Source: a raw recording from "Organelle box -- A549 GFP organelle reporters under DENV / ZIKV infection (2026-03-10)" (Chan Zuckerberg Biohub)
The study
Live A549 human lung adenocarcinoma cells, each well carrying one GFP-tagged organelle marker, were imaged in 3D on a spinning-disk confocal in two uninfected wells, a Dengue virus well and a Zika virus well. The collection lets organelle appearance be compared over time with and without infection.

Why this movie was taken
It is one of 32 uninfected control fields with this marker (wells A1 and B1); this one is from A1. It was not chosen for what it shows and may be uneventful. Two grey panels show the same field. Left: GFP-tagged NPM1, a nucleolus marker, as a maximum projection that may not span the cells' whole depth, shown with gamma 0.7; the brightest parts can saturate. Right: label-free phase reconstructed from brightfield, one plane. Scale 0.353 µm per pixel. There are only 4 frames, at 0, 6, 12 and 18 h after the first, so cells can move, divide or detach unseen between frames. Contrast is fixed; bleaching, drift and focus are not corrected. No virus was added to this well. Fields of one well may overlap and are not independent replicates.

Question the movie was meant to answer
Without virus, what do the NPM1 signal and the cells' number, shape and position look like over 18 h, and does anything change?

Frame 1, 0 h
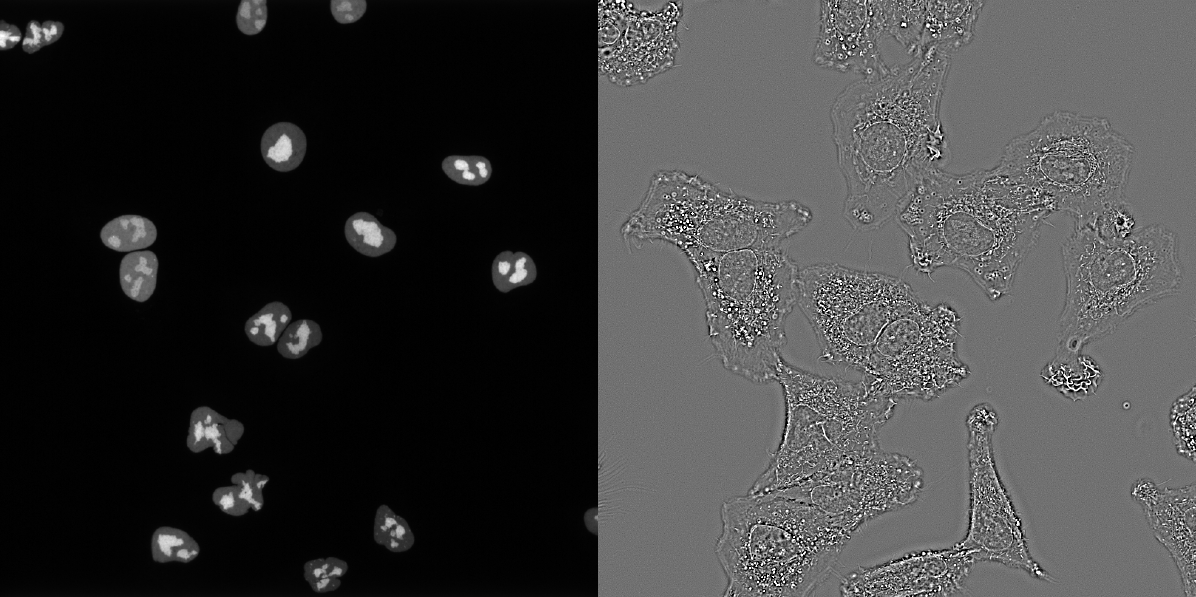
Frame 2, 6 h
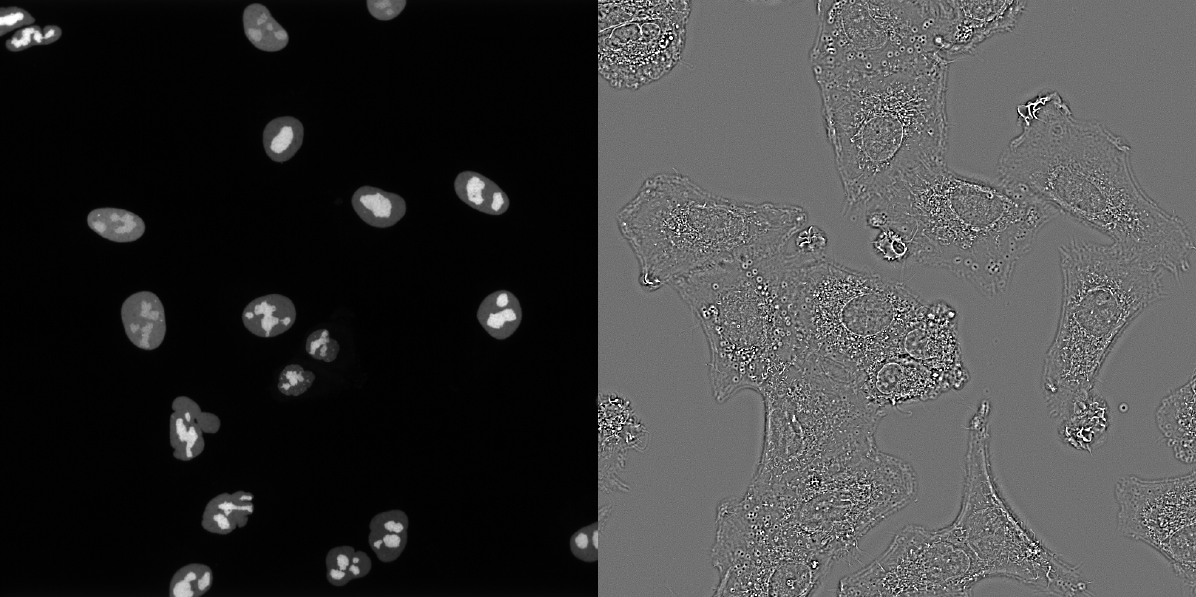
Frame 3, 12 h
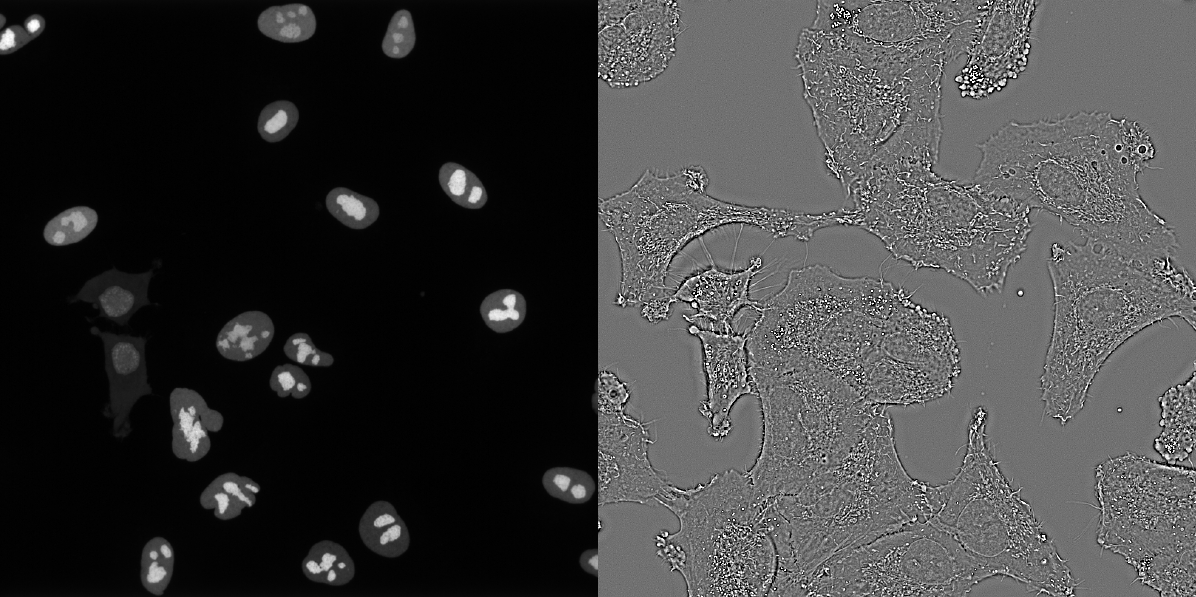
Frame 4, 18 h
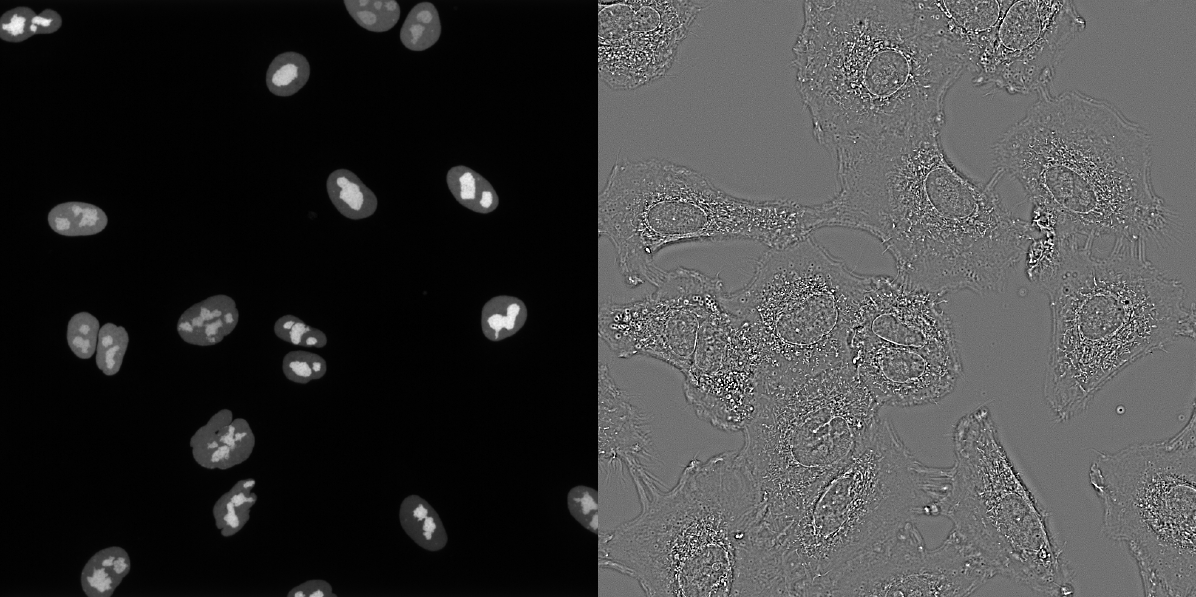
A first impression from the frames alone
Two discrete NPM1-GFP retention states, with the low-contrast state passing through a division. Frames: four nuclei at 0 h have brighter nucleoplasm and dimmer nucleoli (ratio about 1.8) than the rest (about 3.6 to 5). No tracked interphase cell switches class in 18 h, and a low-contrast mother gives two low-contrast daughters (ratio about 2). The class does not depend on contact, since the left pair separates without changing, and its members lie in neighbouring twos, as clonal patches might. Known: nucleolar enrichment of NPM1 depends on its oligomerisation and on its C-terminal nucleolar targeting domain. Inference: a simple expression difference does not readily explain more nucleoplasm together with less nucleolus. Candidates are a mixed line carrying differently edited NPM1 alleles (tag, copy number or an indel on the other allele), or a heritable difference in nucleolar composition or NPM1 modification. If the line is mixed, pooled infected-versus-control averages could change simply because the proportion of the two classes changes.

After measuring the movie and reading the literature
Two stable nucleolus patterns in one reporter line
In about a quarter of the nuclei measured, a tagged nucleolus protein is concentrated about half as strongly as in the rest, and followed cells kept their type for up to 18 hours, which suggests, without proving it, that the reporter line is a mixture of differently engineered cells.

The cause could not be tested: there is no genotype, blot, 3D stack or second nucleolar marker. The pattern could be.

NPM1 is a nucleolar protein that also circulates in the nucleoplasm. At 0 h in this uninfected field, four of 17 nuclei have nucleolus-to-nucleoplasm ratios of 1.8-1.9, and 13 of 13 others 4.0-5.7. Over six movies from four wells, 102 of 401 nucleus-frames are low, with modes at 1.9 and 4.5. Each time point alone, with a cell counted at most once, shows two modes and 0-3 nuclei in the gap. A ratio that uses no nucleolus threshold agrees, with a shallower valley.

Followed cells kept their class: 159 of 161 six-hour links, 42 of 43 chains of three or more frames, and 25 of 25 four-frame chains, of which only six are low. The two switching links look like a tracking error and a nucleus entering mitosis. The high class is not rigid: one nucleus in this movie slid from 4.4 to 2.9. One low mother appears to give two low daughters and one high mother two high ones, by position across a 6-h gap; further low pairs are ambiguous. Inheritance is therefore suggested, not shown. Low nuclei lie near low nuclei more often than chance (0.67-0.77 against 0.28-0.40), still so when neighbours within 28 µm are ignored, but only at two of four times beyond 35 µm, and not clearly in this movie alone.

Expression alone is an unlikely cause, because both classes occur at the same mean intensity in four bands. Level is not irrelevant: low nuclei are slightly dimmer and absent from the brightest 31 nucleus-frames. Focus, clipping and gamma do not easily make two classes side by side, though a maximum projection may alter the ratios.

The best reading is a mixed reporter line (about 0.70, inferred). Tagging is known to leave diverse alleles (PMC11037917), and C-terminal tryptophan mutation releases NPM1 (PMC5133708). The record does not say how the line was made. A long-lasting nucleolar state in identical cells (about 0.17) remains open. Sequencing sorted classes and staining total NPM1 and fibrillarin would decide.

What is left as new is narrow: a two-mode NPM1 ratio in this data set, with field proportions from none to over half. Among uninfected fields the median ratio runs from 2.0 to 4.6, so infected-versus-control comparisons should be made within class. I found no print report of this in ten searches.

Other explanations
1. Heritable or long-lasting nucleolar or NPM1-modification state in genetically identical cells: about 0.17. For: stable over 18 h, patchy, one high nucleus drifts down to 2.9. Against: similar phase contrast (weak), narrow low mode. Not excluded by anything here.

2. Expression level alone with saturable retention: about 0.05. For: the high-class ratio falls as nucleoplasm rises (r = -0.41); low nuclei are slightly dimmer overall (288 against 326; across all nuclei r = 0.39 between log mean intensity and log ratio); none is in the top band. Against: both modes within equal-intensity bands, and low nuclei have more nucleoplasm and less nucleolar signal. Intensities are from a projection, not 3D totals.

3. Transient state (early G1, prophase, nucleolar stress): about 0.05. For: newborn and near-mitotic nuclei can read low. Against: 6 of 6 four-frame low chains stay low; equal median area (1365 and 1373 px).

4. Imaging: about 0.03. Maximum projection or height could change the ratio somewhat, and no stack was available; but both classes lie side by side in one frame and the ratio does not follow area (r = 0.03 and -0.08). Clipping only lowers high ratios. Gamma is monotonic, so it cannot create separated groups; the raw-grey comparison is therefore not independent evidence. No temporal averaging is involved. 6-h sampling could hide brief switches.

5. Infection as the cause: rejected, both classes are in uninfected wells.

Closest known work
Nearest opened: PMC11037917 (passages). Split-mNeonGreen tagging in iPSCs gives clones with tag, mutated tag, indel and wild-type alleles; homozygous clones can be brighter; clonal isolation is advised. Same: mixed genotypes after tagging. Differs: iPSCs and other proteins; the passages report brightness, not a two-mode nucleolar ratio. Left as new: the two-mode NPM1 ratio in this A549 data set and its uneven mix across control fields.

PMC5133708 (opened, passages): GFP-NPM1 leaves nucleoli under oxidative stress through C275 glutathionylation; W288/290A is nucleoplasmic. Same: reduced nucleolar retention. Differs: induced or deliberately mutant, not coexisting classes in unstressed cells.

PMC5838202 (opened, passages): nucleoplasmic and nucleolar NPM1 complexes separated from HeLa. Differs: biochemical pools, not cell classes.

Seen in search lists only, not opened: PMC5827731, PMC13663732, PMC4786410, PMC5707013, PMC13228484.

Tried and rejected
Rejected as whole explanations: saturation, nuclear area, mean intensity (class-blind bands), newborn or near-mitotic nuclei, DENV frame dimming, infection. Withdrawn from my first version: the high-only intensity-matched comparison (circular) and raw-grey separation as independent evidence (a monotonic transform). Two automatic switches were judged by eye in crops, one mislink and one probable mitotic entry; they stay in the counts. Not relied on: the high-class saturation slope (0.59, clipped nuclei dropped) and nucleolar area per class (0.32 against 0.41, set by an intensity threshold). Three components fit worse than two. Not all divisions in the other movies were scored.

